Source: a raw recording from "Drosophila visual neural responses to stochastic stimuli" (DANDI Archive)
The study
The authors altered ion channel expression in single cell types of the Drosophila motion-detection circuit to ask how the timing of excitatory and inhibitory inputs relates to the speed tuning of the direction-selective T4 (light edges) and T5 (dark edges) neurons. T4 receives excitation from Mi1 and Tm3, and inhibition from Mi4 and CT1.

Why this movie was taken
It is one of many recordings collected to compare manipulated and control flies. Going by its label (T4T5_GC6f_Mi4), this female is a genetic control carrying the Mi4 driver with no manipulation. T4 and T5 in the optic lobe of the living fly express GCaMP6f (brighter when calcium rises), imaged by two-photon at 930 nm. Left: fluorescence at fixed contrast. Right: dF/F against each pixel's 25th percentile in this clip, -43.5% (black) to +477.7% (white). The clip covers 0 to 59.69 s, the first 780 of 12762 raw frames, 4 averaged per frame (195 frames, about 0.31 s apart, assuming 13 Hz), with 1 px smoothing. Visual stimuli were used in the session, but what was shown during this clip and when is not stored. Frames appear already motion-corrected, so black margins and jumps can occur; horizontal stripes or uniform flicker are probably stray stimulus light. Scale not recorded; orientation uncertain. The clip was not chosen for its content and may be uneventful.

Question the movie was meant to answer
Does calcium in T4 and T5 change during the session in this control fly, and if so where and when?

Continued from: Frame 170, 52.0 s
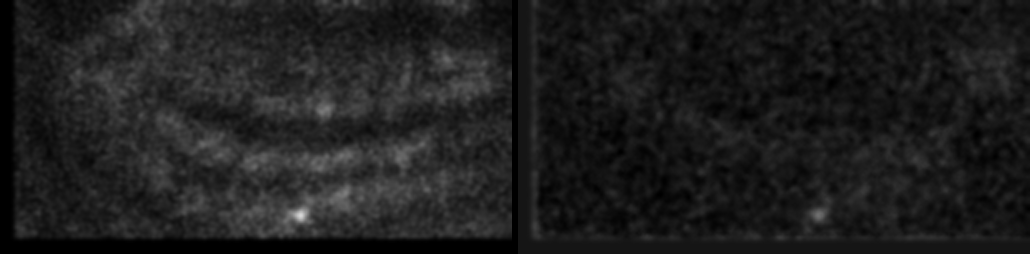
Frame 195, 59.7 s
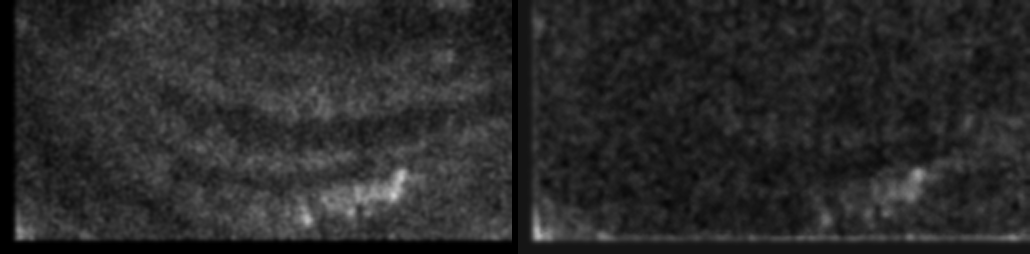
T4 and T5 rest for about four seconds, then two groups of terminals become active as the stray light climbs again from 56.6 s. Calcium is low throughout the layers by 56.0 s. The far group beyond the dark gap, in the place of the sustained response at 36–44 s, rises by 57.2 s, holds from 57.5 to 58.8 s and is almost back to rest now.

In the outermost layer, a short streak at 57.2 s is followed by spots farther from the curved end at 58.5 s, and now by a strip of terminals brightest at its far end. That progression is opposite in direction to the 46 s advance. It resembles the spread along this same layer at 8.3–11.4 s, which also came with rising light. The likeness suggests that a similar light edge is crossing the same columns again, driving T4 terminals in turn. The banding looks paler largely because the background has risen, so a focus shift is not needed to explain the strip.

The compact spot from 49.8 s fades by 56.0 s while the layers hold, so lingering calcium is the likelier explanation for it.

As the clip ends, activity remains local and intermittent, never filling a layer.

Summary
T4 and T5 compute the direction of moving light and dark edges by comparing excitation and inhibition arriving with different delays. From other work their terminals form four direction-tuned lobula plate layers (PMC7069908), which the stacked bands probably represent. Calcium was near rest until about 8 s, then changed in ordered local responses. Outermost-layer terminals became active from 8.3 s, and at 11.7–13.5 s activity advanced from the curved end around the bend into the outermost layer. The same advance recurred at 24.0–25.8 s. In the layers lining the dark gap, activity moved the opposite way, toward the curved end, at 32.9–35.1 s and again, more strongly, at 45.5–47.1 s. Fixed groups held raised calcium at about 14–21 s and 36–44 s. After rest near 53–56 s, the outermost sequence began again at 57–59.7 s. An even background, probably stray stimulus light, rose at 8–12.6, 32–38 and from 56.6 s and fell at 21–28 and 44–52 s. No layer ever filled with activity.

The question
Yes. Calcium in T4 and T5 changes, in local patches that last from under a second to several seconds, in the outermost layer, along and beyond the gap, and at the curved end. The changes are very probably visually evoked: each advance recurs about 12.3 s later along the same path, background light rises or falls with them, and another control fly with the same driver shows curved-end responses at the same times (the 12, 24 and 46 s bursts match best at zero delay). Slight tissue movement accompanied the bursts near 12 and 24 s but was much smaller than the travel of the active front, and it was about a pixel or less at 33–35 and 45–47 s. Without the stored stimulus I cannot assign direction or speed tuning, separate T4 from T5 with certainty, or compare this control with manipulated flies.

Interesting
First, each path was followed twice, once as background light rose and once as it fell. T4 terminals may have followed a light edge and T5 terminals a dark edge through the same columns. I am fairly sure of the repeat, less of the cell types. Imaging T4 or T5 alone with stimulus times would test it.

Second, the two paths ran in opposite directions in neighbouring layers, as expected if adjacent layers prefer different directions. I am fairly sure of the opposite order, not of the directions. Mapping receptive fields and presenting single edges in each direction would test it.

Third, some groups held calcium for seconds while the background light stayed high, longer than GCaMP6f decay alone would predict, and lost it at different times. Sustained input after the edge has passed could explain this, and slow inputs such as Mi4 might shape it. I am sure of the timing, not the cause. Long static steps of light, with voltage imaging and a calcium-insensitive marker to exclude focus changes, would test it.

